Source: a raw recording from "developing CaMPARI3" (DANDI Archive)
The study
CaMPARI is a fluorescent calcium sensor that violet light converts permanently from green to red while calcium is high. Its fluorescence also dims reversibly when it binds calcium, the opposite sign to GCaMP. To develop CaMPARI3, the authors expressed CaMPARI1 and candidate variants in mice with viral vectors and compared them by two-photon imaging of the living visual cortex.

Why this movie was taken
It is one of many recordings made to compare variants. Living mouse phpV9-4 (P60, sex unknown) expresses CaMPARI1 variant 9 from a retro-orbitally injected PHP.N-capsid virus. Imaging is at 950 nm, 80 µm deep by the recording's name, during visual stimulation whose type and timing are not stored. Left: fluorescence, darker when calcium rises. Right: the same area, with the fall below each pixel's 85th percentile in units of estimated noise, so dimming is white. The clip lasts 59.6 s, 150 frames 0.4 s apart, each averaging 12 raw frames (30 Hz), with smoothing in time and space. It is a 172x172 px crop of 512x512, enlarged 2-fold, chosen using the authors' traces, so not a random sample. Scale not recorded. Motion and bleaching are uncorrected; movement, bleaching, stray light or vessel shadows can show on the right, and faint flickering mottle is noise.

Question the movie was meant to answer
Does this variant's fluorescence change in the living cortex during visual stimulation, and if so where, when and for how long?

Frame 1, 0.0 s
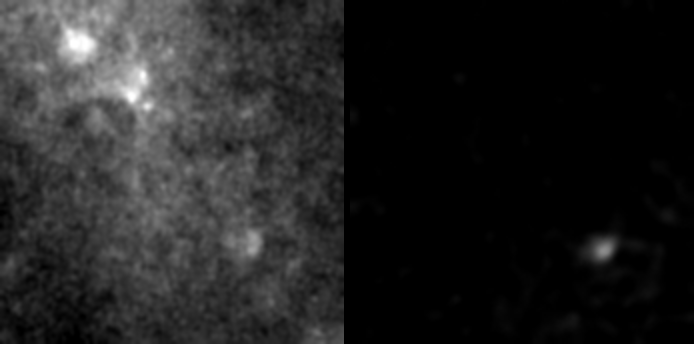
The tissue is superficial visual cortex in a living mouse, where a few cell bodies carry enough CaMPARI1 variant 9 to stand out from a diffuse haze. In mouse visual cortex the border between layers 1 and 2 typically lies near 120 µm (PMC7092962), so if 80 µm is measured from the brain surface these are probably layer 1 neurons or the shallowest layer 2 cells. The haze is probably neuropil, the mesh of fine dendrites and axons, plus out-of-focus fluorescence. When a neuron spikes, voltage-gated channels admit calcium, which the sensor's calmodulin domain binds. This dims the green fluorophore reversibly, and brightness returns as pumps and exchangers clear the calcium. Permanent conversion to red would need violet light, so here only the reversible dimming is being read. The movie tests whether that dimming appears in these cells during visual stimulation.

The clip opens with one cell already below its own bright level: the isolated soma, well away from the two brightest labelled bodies, shows a compact patch of dimming about the size of its body, while those two and the surrounding neuropil show almost none. A rise of calcium in this single cell, begun before the clip, is the likeliest reading, because a shadow or bleaching should affect its neighbours too. A small local shift of the tissue is not excluded by one frame. Recovery of brightness would support calcium, but stimulus timing is unknown, so the cause of any activity stays open.

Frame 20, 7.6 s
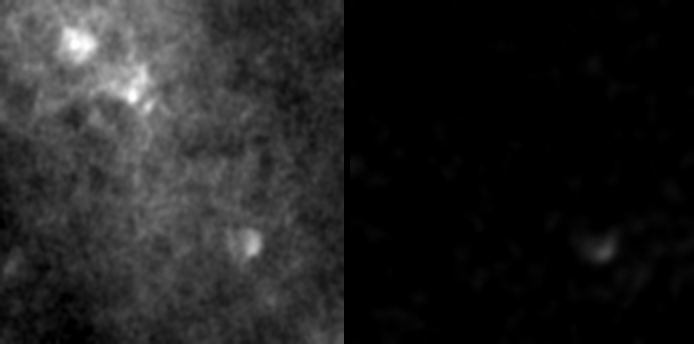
The isolated neuron regains a little brightness and then stops, so its calcium probably falls only part of the way and then stays raised. Its brighter side gains about 6% in the first 1.6 s and then holds nearly level to 7.6 s, where its contrast over the surrounding tissue is still only about two thirds to three quarters of its bright level. The dimming now shows as a faint crescent on one side of the soma, which understates how much remains. Bleaching cannot explain a gain in light, and the two brightest labelled bodies show no matching step, which argues against a change in illumination. The partial recovery therefore supports the calcium reading.

A level that stays low for about six seconds is long for the calcium left by a brief spike burst, which pumps and exchangers usually clear from a soma faster. Purified CaMPARI1 releases calcium at about 0.29 per second, a time constant near 3.4 s (PMC6202339), so the sensor itself could stretch a fall over several seconds; this variant's own rate is unknown. Slow release alone should give a continuing rise rather than a level, so probably the cell also keeps firing at a low rate. No other cell clearly joins in.

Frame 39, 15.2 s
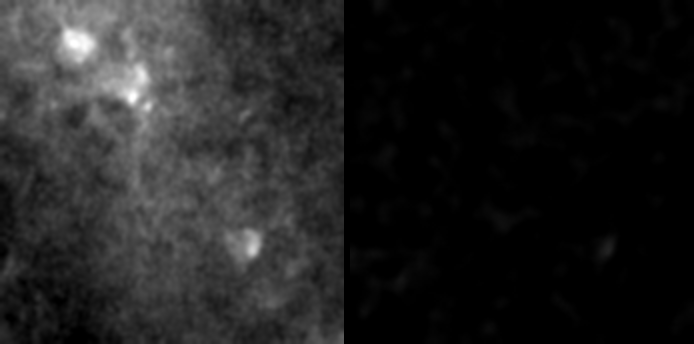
The isolated neuron takes in calcium again before it has recovered, probably through renewed spiking rather than one long decay. Its dimming starts to strengthen at about 8.4 s, is deepest at 11.6 s, and covers much of the soma. Brightness then rebounds: the brighter side regains well over half of its lost light by 13.6 s, slips slightly near 14.4 s, and at 15.2 s is still roughly 8% below its bright level, although only a trace of dimming stands out. The tissue within a soma's width or two dims by about 2% in the same seconds, while the two brightest bodies and the more distant neuropil do not follow, which argues against a lamp change or a shift of the whole tissue.

The quick part of this recovery, over about two seconds, is somewhat faster than the 3.4 s expected from calcium release by purified CaMPARI1. Calcium in the cell therefore probably fell promptly, and the longer raised level before it fits continuing firing better than slow release alone. The leftover dimming lies on the soma's brighter side, perhaps because more cytoplasmic sensor is in focus there. Without stimulus times, a visual response cannot be told from spontaneous activity.

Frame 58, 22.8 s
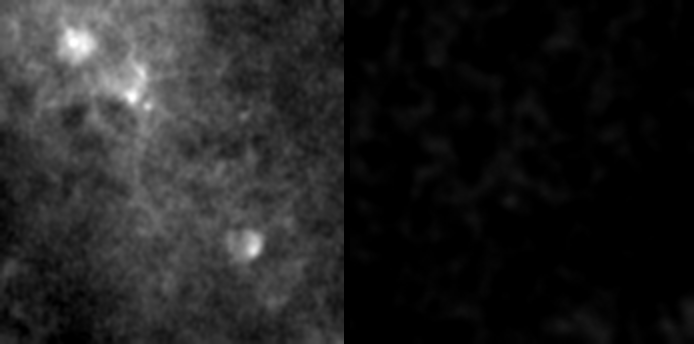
The isolated neuron finishes clearing its calcium by about 16.4 s and is then mostly quiet. From there to 22.8 s the soma stays close to its own bright level, with one shallow, brief dip near 19.6 s that has fully reversed by 20.8 s. Probably firing has stopped or become too sparse for this variant to report, while pumps and exchangers keep resting calcium low. The brief dip could be a small calcium rise, but one of the two brightest bodies also loses about 3% of its light from 18.4 to 19.2 s, so slight movement of the tissue is as likely. The sustained return shows that the sensor's dimming is reversible, and gives a quiet baseline against which the long earlier dimming stands out.

At rest, the soma is bright on one side and paler on the other. The pale part may be the nucleus, if the sensor is largely kept out of it, which would fit the earlier idea that leftover dimming followed the sensor-rich cytoplasm.

The other brightest body stays nearly level. Faint mottling in the neuropil from 19.2 s is no stronger than noise or slight drift, so it is not evidence of network activity.

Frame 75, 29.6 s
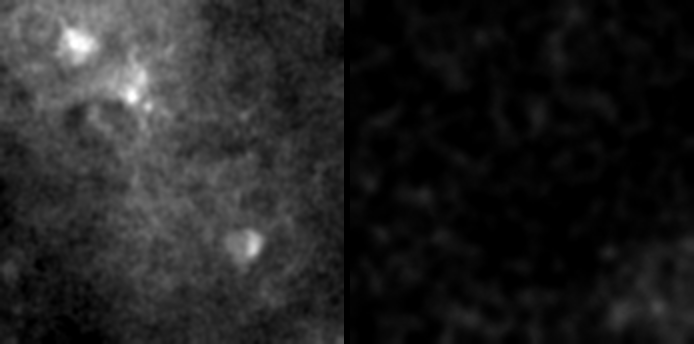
The isolated neuron stays mostly near rest, but its light begins to waver. Between about 25 and 27.6 s the whole soma loses about 6%, then regains roughly half of this by 28.8 s before slipping again toward 29.6 s; only a small, faint spot of dimming marks this near its brighter side. A small calcium rise could do it. However, one of the two brightest bodies loses about 3% between 26.4 and 27.6 s, so a slight movement of the tissue may account for part of the dip. Compared with the deep dimming earlier, this is minor, and no new episode is established.

The neuropil beyond the isolated soma dims more lastingly. On the side farthest from the two brightest bodies it falls by nearly a tenth between about 22 and 28 s and stays low, in a broad area with no cell outline. Many axons and dendrites taking in a little calcium together could produce this. So could a local focus shift, or more blood in overlying vessels absorbing light. In mouse visual cortex, calcium-insensitive GFP also appears to dim during drifting gratings because of such blood-volume effects (PMC12119086). Whether the area recovers will help: bleaching should not reverse, though these other causes could.

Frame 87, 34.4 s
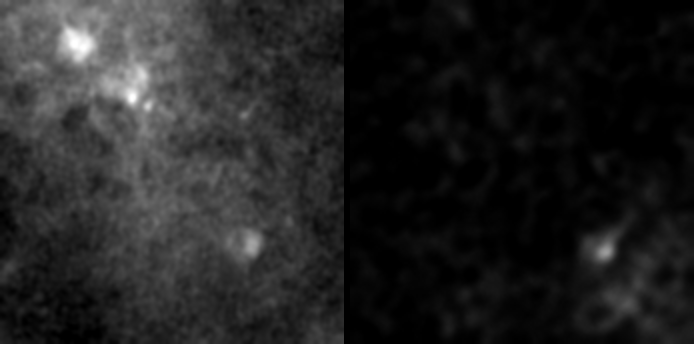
The isolated neuron enters a third calcium episode, and this one builds slowly. Dimming grows on the soma's brighter side from 30.4 s, spreads toward the paler side by 32.0 to 32.8 s, and is strongest at 34.4 s, when the soma itself looks visibly duller. A climb over about four seconds suggests repeated firing, with calcium entering faster than pumps and exchangers remove it, rather than one brief burst. The faint spot at 29.6 s, left open earlier, now looks like the probable start of this rise.

A thin process leaving the soma also dims, clearly by 33.6 s and further along by 34.4 s, losing more light than the tissue on either side of it. It is probably a proximal dendrite, where backpropagating spikes are known to open calcium channels. This cell-shaped pattern favours calcium over drift.

The two brightest bodies show no matching fall. The broad neuropil area that dimmed earlier stays low without recovering, and the tissue closer to the soma now starts to lose a little light as well. This wider dimming is too weak and diffuse to assign to neuropil calcium rather than to a vessel shadow or focus.

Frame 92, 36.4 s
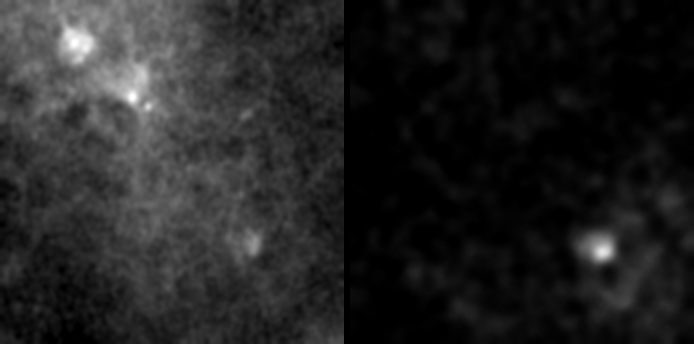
The isolated neuron's calcium probably keeps rising, so 34.4 s was not the peak of this third episode. Its soma dims further at nearly every step to 36.4 s, most strongly on the brighter side but increasingly across the paler side, and the cell now stands out less from the neuropil. A climb lasting about six seconds fits continued firing, with calcium entry still outpacing removal.

The process attached to the soma becomes hard to trace by 35.6 s, but it has not recovered. Its light stays about as low as at 34.4 s; it is lost to view mainly because the tissue on either side has now dimmed too. A dendrite that still holds raised calcium remains possible, although its signal is too close to the noise to follow step by step.

The nearby tissue, out to two or three soma widths, has begun to dim with the soma, though by only a few percent. Neuropil calcium around an active cell, or extra blood in an overlying vessel, could each do this. Neither should remove so much light from the soma alone: the two brightest bodies and the distant neuropil show no matching fall, so a lamp change or a focus shift of the whole field is an unlikely cause.

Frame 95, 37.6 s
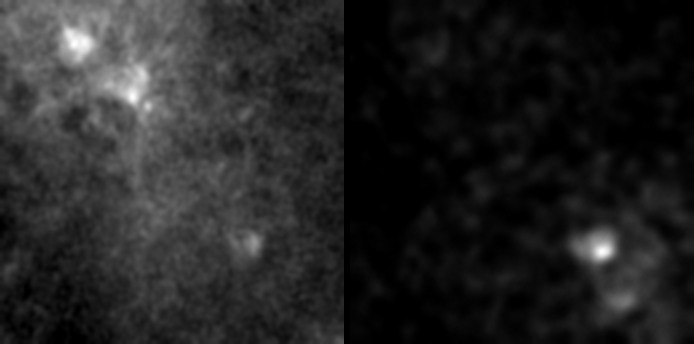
The isolated neuron's calcium is probably still rising, but more slowly. Its soma loses only about another 2% of its light from 36.4 to 37.6 s. About seven seconds after the rise began there is no recovery, which would fit continued firing with calcium entry coming close to balance with removal.

A second, weaker patch of dimming forms beside this neuron, about a soma's width or two away. It strengthens from a faint band into a compact spot by 37.2 to 37.6 s, joined to a dim haze reaching toward the soma. A small, faint, roughly rounded body lay here while the isolated neuron was quiet, and it now nearly disappears into the neuropil. It dims more than the tissue around it, so probably it is a weakly labelled or slightly out-of-focus neighbour, or a dendrite of the same cell, taking in calcium together with the soma.

The haze covers a broader area of tissue around both, which is several percent duller than during the quiet period. This could be neuropil calcium or a vessel shadow. The two brightest bodies show no such fall. Their fine detail flickers, but no more than it did while the isolated neuron was quiet, so a focus shift of the whole field is not a good explanation.

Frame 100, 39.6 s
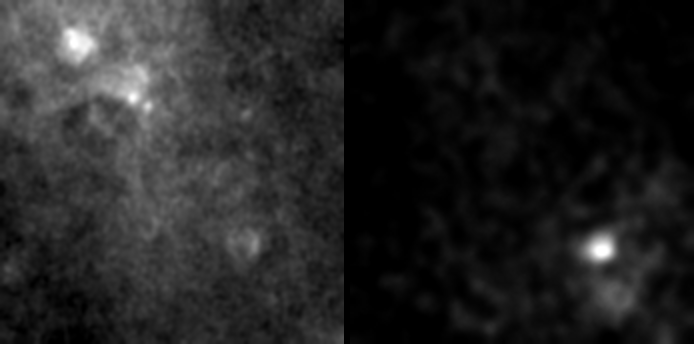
The isolated neuron's calcium reaches its highest level in this episode, by this sensor. Dimming on the soma deepens until about 38.8 to 39.2 s, then holds; by then its brighter side stands out from the surrounding tissue by only about two fifths as much as when quiet. About nine seconds after this episode began, that fits continued firing that first kept calcium entry above removal and now just matches it. A sensor close to saturation could also flatten the signal, which this movie cannot tell apart.

The soma's paler side looks slightly brighter from 39.2 s, so that the cell briefly resembles a pale-centred ring. The change is little more than noise, and calcium normally spreads through a soma in well under a second, so it is not evidence of separate calcium levels in the two halves.

The neighbouring faint body is at its dimmest near 38.0 to 38.4 s, then regains a little light and shows as a roughly ring-shaped area of dimming. Its timing close to the soma's own low point supports shared activity, though it could be either a second cell or part of this one. The two brightest bodies keep their light.

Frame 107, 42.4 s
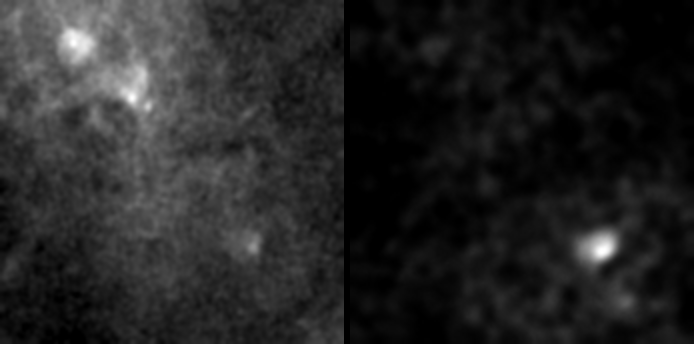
The isolated neuron holds high calcium about twelve seconds into this episode. Its soma's overall light is flat from 39.6 to 42.4 s, varying by about 1%, and the small changes in the shape of its most dimmed part are no larger than noise. Entry and removal are therefore probably balanced by continued firing, or the sensor is too nearly saturated to show more.

The process attached to the soma shows faintly again near 41.6 to 42.0 s, together with the soma's paler side, before weakening at 42.4 s. Spikes invading a dendrite could do this, but the change is at the edge of what can be distinguished and the soma's core does not deepen with it.

The neighbouring faint body remains dimmed, even though its patch looks smaller after 40.4 s as the tissue around it changes. The tissue within a soma's width of the active neuron is by now close to a tenth duller than when the cell was quiet, and the loss weakens steadily with distance. Neither bright body shares it. Neuropil calcium and shading by a nearby vessel are both possible, and the soma's loss is much larger than either would explain.

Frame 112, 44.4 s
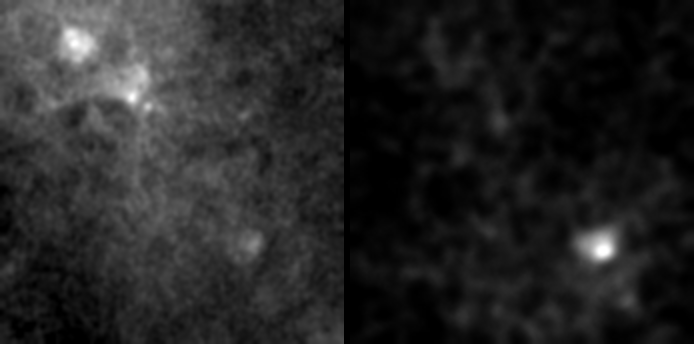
The isolated neuron is still in its third calcium episode, now about fourteen seconds long, and its calcium stays high without any clear change. The soma's light is level to within about 1% from 42.4 to 44.4 s, with a slight low on its brighter side at 44.0 s that is no larger than noise. Continued firing that keeps calcium entry matched to pumping is the simplest explanation, since a single burst should have begun to clear well before this even with a slow sensor.

Small alternations between the soma's brighter and paler sides are of the same size as the flicker in ordinary neuropil, so they say nothing reliable about calcium within the cell. The thin process below one of the two brightest bodies grows clearer again, but it has come and gone in this way since the start of the clip, including when the isolated neuron was quiet.

Neither bright body dims with the active neuron; both fade slowly, as bleaching or drift would cause. The neighbouring faint body stays dimmed inside a faint, incomplete ring, still consistent with activity shared with the main soma.

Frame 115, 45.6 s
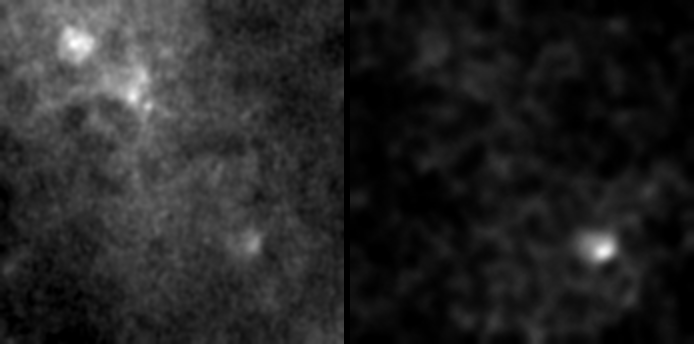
The isolated neuron's calcium may be starting to fall, about fifteen seconds into its third episode. The most strongly dimmed core, on the soma's brighter side, shrinks and weakens step by step from 44.4 to 45.6 s, and that side regains about 4% of its light. Firing has probably slowed enough for pumps and exchangers to remove calcium slightly faster than it enters. The loss is small: most of the soma is still clearly dimmed, so calcium is far from its quiet level, and a change this small is not yet a confirmed recovery.

The paler side keeps a broad, moderate dimming, and its smaller gain is within the noise.

The two brightest bodies continue their slow fade without a matching change. Beside the active neuron, the neighbouring faint body has also regained a little light since its low point, though its patch still forms a faint ring of dimming. It therefore still follows the soma, but too weakly to say whether it is a second cell or part of the same one.

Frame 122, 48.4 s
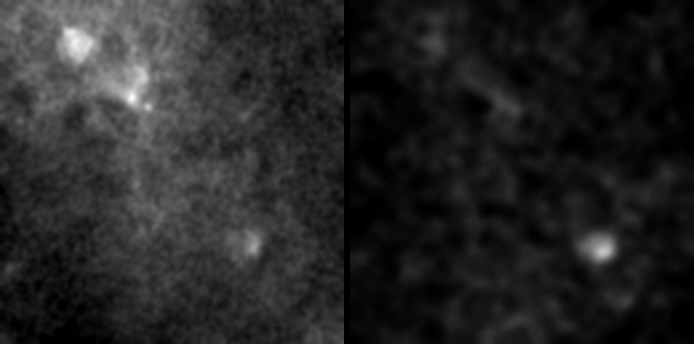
The isolated neuron now seems to be clearing calcium, about eighteen seconds into its third episode. Its most strongly dimmed core holds steady through about 46.4 s, then weakens from 47.2 s and most clearly by 48.4 s, while the soma's brighter side regains light. The fall suspected at 45.6 s therefore paused before resuming. Probably firing is slowing unevenly, so that pumps and exchangers gradually gain on calcium entry. Much of the soma is still dimmed, so calcium remains above its quiet level.

The attached process shows faintly around 46.4 to 47.2 s and is then hard to see, but its light has not clearly risen, so it gives no evidence that the dendrite clears before the soma.

From 47.6 s a faint, elongated streak of dimming forms across the edge of one of the two brightest bodies. A dendrite taking in calcium is possible, but its edge-hugging shape, without loss across the whole body, fits a very slight movement at least as well.

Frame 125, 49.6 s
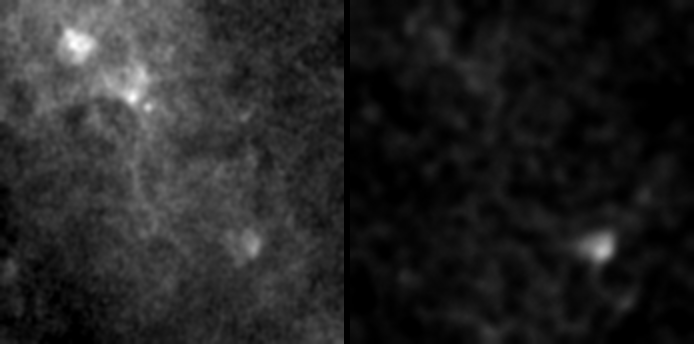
The isolated neuron's recovery has nearly stalled: about nineteen seconds into this episode its calcium is still raised. The soma's core keeps almost the same moderate dimming from 48.4 to 49.6 s, so the clearing noted at 48.4 s has slowed. Probably low-rate firing still admits about as much calcium as pumps and exchangers remove.

The dimmed area changes shape more than strength. It draws in to a compact spot by 49.2 s, then tapers outward on the soma's paler side at 49.6 s, while a faint thread shows below the soma. Calcium entering the bases of dendrites could do this, but without a deeper somatic rise, changes this small are as likely to be noise.

The streak at the bright body's edge is gone by 49.2 s, so it lasted only a second or two. Neither bright body dims as a whole, and nothing else follows the streak, so its cause stays open between slight movement, noise and a small calcium signal.

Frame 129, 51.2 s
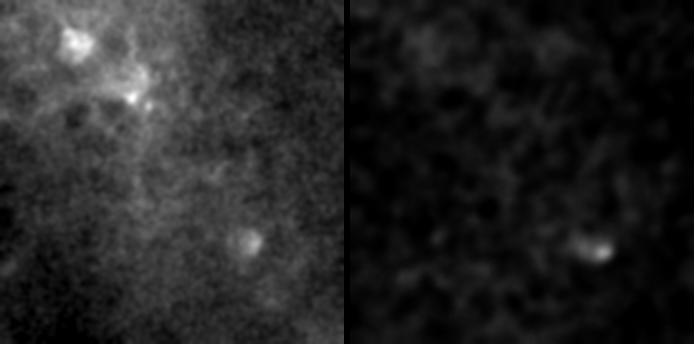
The isolated neuron's calcium is probably falling again, about twenty-one seconds into its third episode, so the near-stall at 49.6 s was only a pause. The soma's dimming stays moderate through 50.0 s, then weakens steadily to 51.2 s as the cell regains brightness and stands out from the neuropil as a rounder body. Firing has probably dropped enough for pumps and exchangers to gain on calcium entry.

The remaining dimming forms a band along one edge of the soma, strongest on the brighter side. Calcium should not stay divided like this within one soma, so the band probably reflects where most sensor is in focus, with noise added.

The recovery is shared. The neighbouring faint body regains light over the same second or two and begins to show again against the tissue around it. The two brightest bodies do not brighten, so a change in illumination or a focus shift of the whole field would not explain why these two structures recover together. The faint thread below the active soma disappears by 50.4 s, so dendritic calcium there remains unproven.

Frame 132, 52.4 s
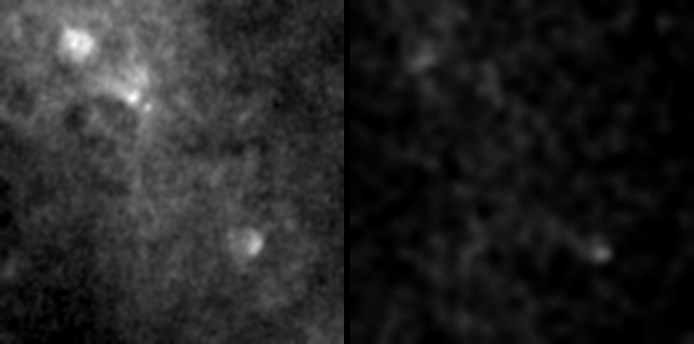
The isolated neuron keeps clearing calcium, about twenty-two seconds into its third episode, with no new pause. Its remaining dimming weakens at each step from 51.2 to 52.4 s. The band along the soma's edge fades first, leaving a small, faint spot on the brighter side, while the soma stands out as a fuller, brighter body. Recovery is well past half but not finished: the brighter side is still about a tenth below its quiet level, more than the faint remaining spot suggests.

This decline has taken about eight seconds with pauses, whereas more than half of the second episode's recovery took about two. The same sensor in the same cell can therefore recover faster, so firing probably tapered off here rather than stopping abruptly. The leftover spot probably marks sensor-rich cytoplasm.

From 52.0 s a weak patch of dimming appears at the edge of one of the two brightest bodies, whose interior stays bright. Without any loss across that cell, it is not evidence of calcium there.

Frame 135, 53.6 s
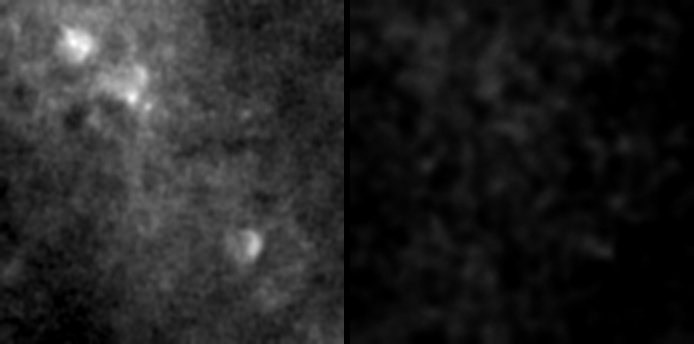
The isolated neuron is in the later part of clearing its calcium, about twenty-three seconds after its third episode began. The small leftover spot on the soma's brighter side weakens from 52.4 s into a faint smear by 53.6 s, when that side is still about 8% below its quiet level and rising. Firing has probably stopped or become too sparse to report, letting pumps and exchangers bring calcium toward rest. A dim tail between the soma and the tissue beside it fades by about 53.2 s. It could be the last calcium in a dendrite, but it is too weak to separate from neuropil or movement.

The soma again shows the bright and paler sides it had while quiet around 22.8 s. This return after so long a dip rules out bleaching as its main cause and supports reversible sensor dimming. The neighbouring faint body and the tissue around both have brightened with it, so whatever dimmed them was reversible too.

The weak patch at the bright body's edge also disperses, and that body stays bright, so no activity is established there.

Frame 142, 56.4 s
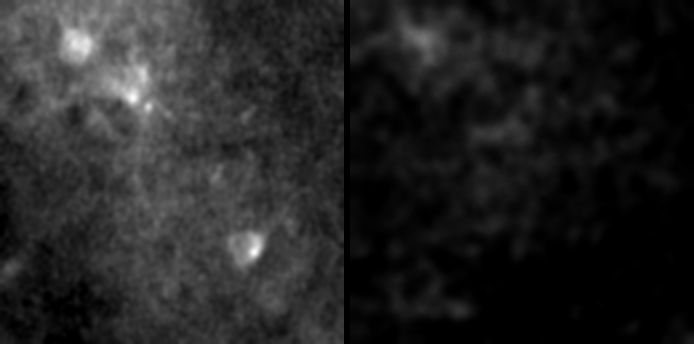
The isolated neuron's calcium is probably back at rest. Its recovery completes by about 55.6 s, after a short pause near 54.8 s, so firing has stopped or is too sparse to report, as after the second episode. The soma then becomes slightly brighter than in its earlier quiet period, and it has shifted by a small fraction of its width, so part of this last gain is probably movement rather than calcium.

One of the two brightest bodies, the one farther from the isolated neuron, may now be taking in calcium. A diffuse haze of dimming appears around it by 55.2 s and concentrates over it by 56.4 s, while the soma loses about 3% of its light. The earlier patches near these bodies hugged an edge; this one overlaps the cell, which makes a calcium rise, probably from spiking, more plausible. It is still weaker than the isolated neuron's episodes, however.

The optical section is probably shifting too: the isolated soma becomes more angular with a sharper bright spot. A focus change could therefore dim the bright body as well, and whether the loss deepens or recovers will help.

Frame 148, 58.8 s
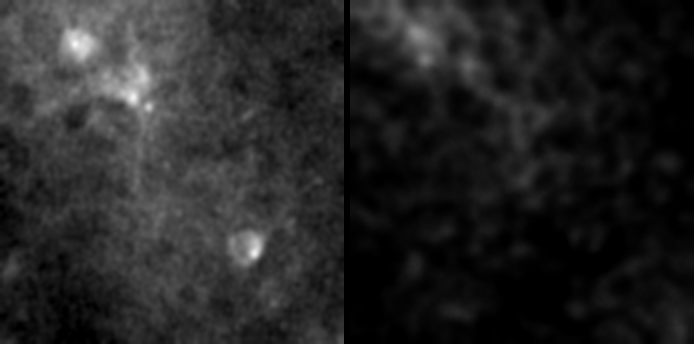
The bright body farther from the isolated neuron dims a little more, so a calcium rise there stays possible but unproven. It loses about another 2% of its light by 58.4 s, and its dimming stretches past the soma before breaking into a broad patch and a small spot at the cell's lower edge by 58.8 s. Calcium from spiking should fill the soma rather than divide like this. The whole cell image has also shifted slightly and the tissue around it has lost light, so movement could cause much of the change.

From 58.0 s a thin, faint band of dimming also forms along the edge of the other bright body and into the neuropil beyond it. A dendrite or axon taking in calcium could look like this, but an edge-hugging band during a shift of the tissue fits movement better.

The isolated soma turns from angular to round and pale-centred, and from 58.0 s its brighter side starts to lose light, by about 4% at 58.8 s. The tissue beside it dims slightly as well. This may be the first sign of new calcium entry, or the same shift of the optical section.

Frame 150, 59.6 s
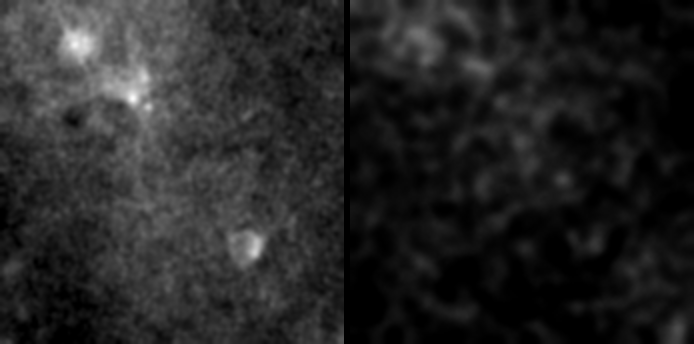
The isolated neuron may be starting to take in calcium again as the clip ends. Its brighter side has lost close to a tenth of its light since 57.6 s, falling at every step to 59.6 s, as a faint, two-pronged patch of dimming grows on the soma. The tissue beside it and the neighbouring faint body dim as well, as they did in the third episode. The fall is still far smaller than the earlier episodes, it starts from an unusually bright level, the tissue has been shifting, and the last frame is noisier, so no fourth episode is established.

The bright body farther from this neuron regains a little light without clearly recovering, and the band beside the other bright body breaks into patches. Movement still explains both at least as well as calcium.

Overall, this variant probably reports calcium in one neuron: dimmed from the start to about 16 s, with a partial recovery and then a second low at 11.6 s, and again from about 29 to 55 s. A faint neighbouring body dims and recovers with it, and so does the tissue around them, for reasons left open. Without stimulus times, none can be called a visual response.

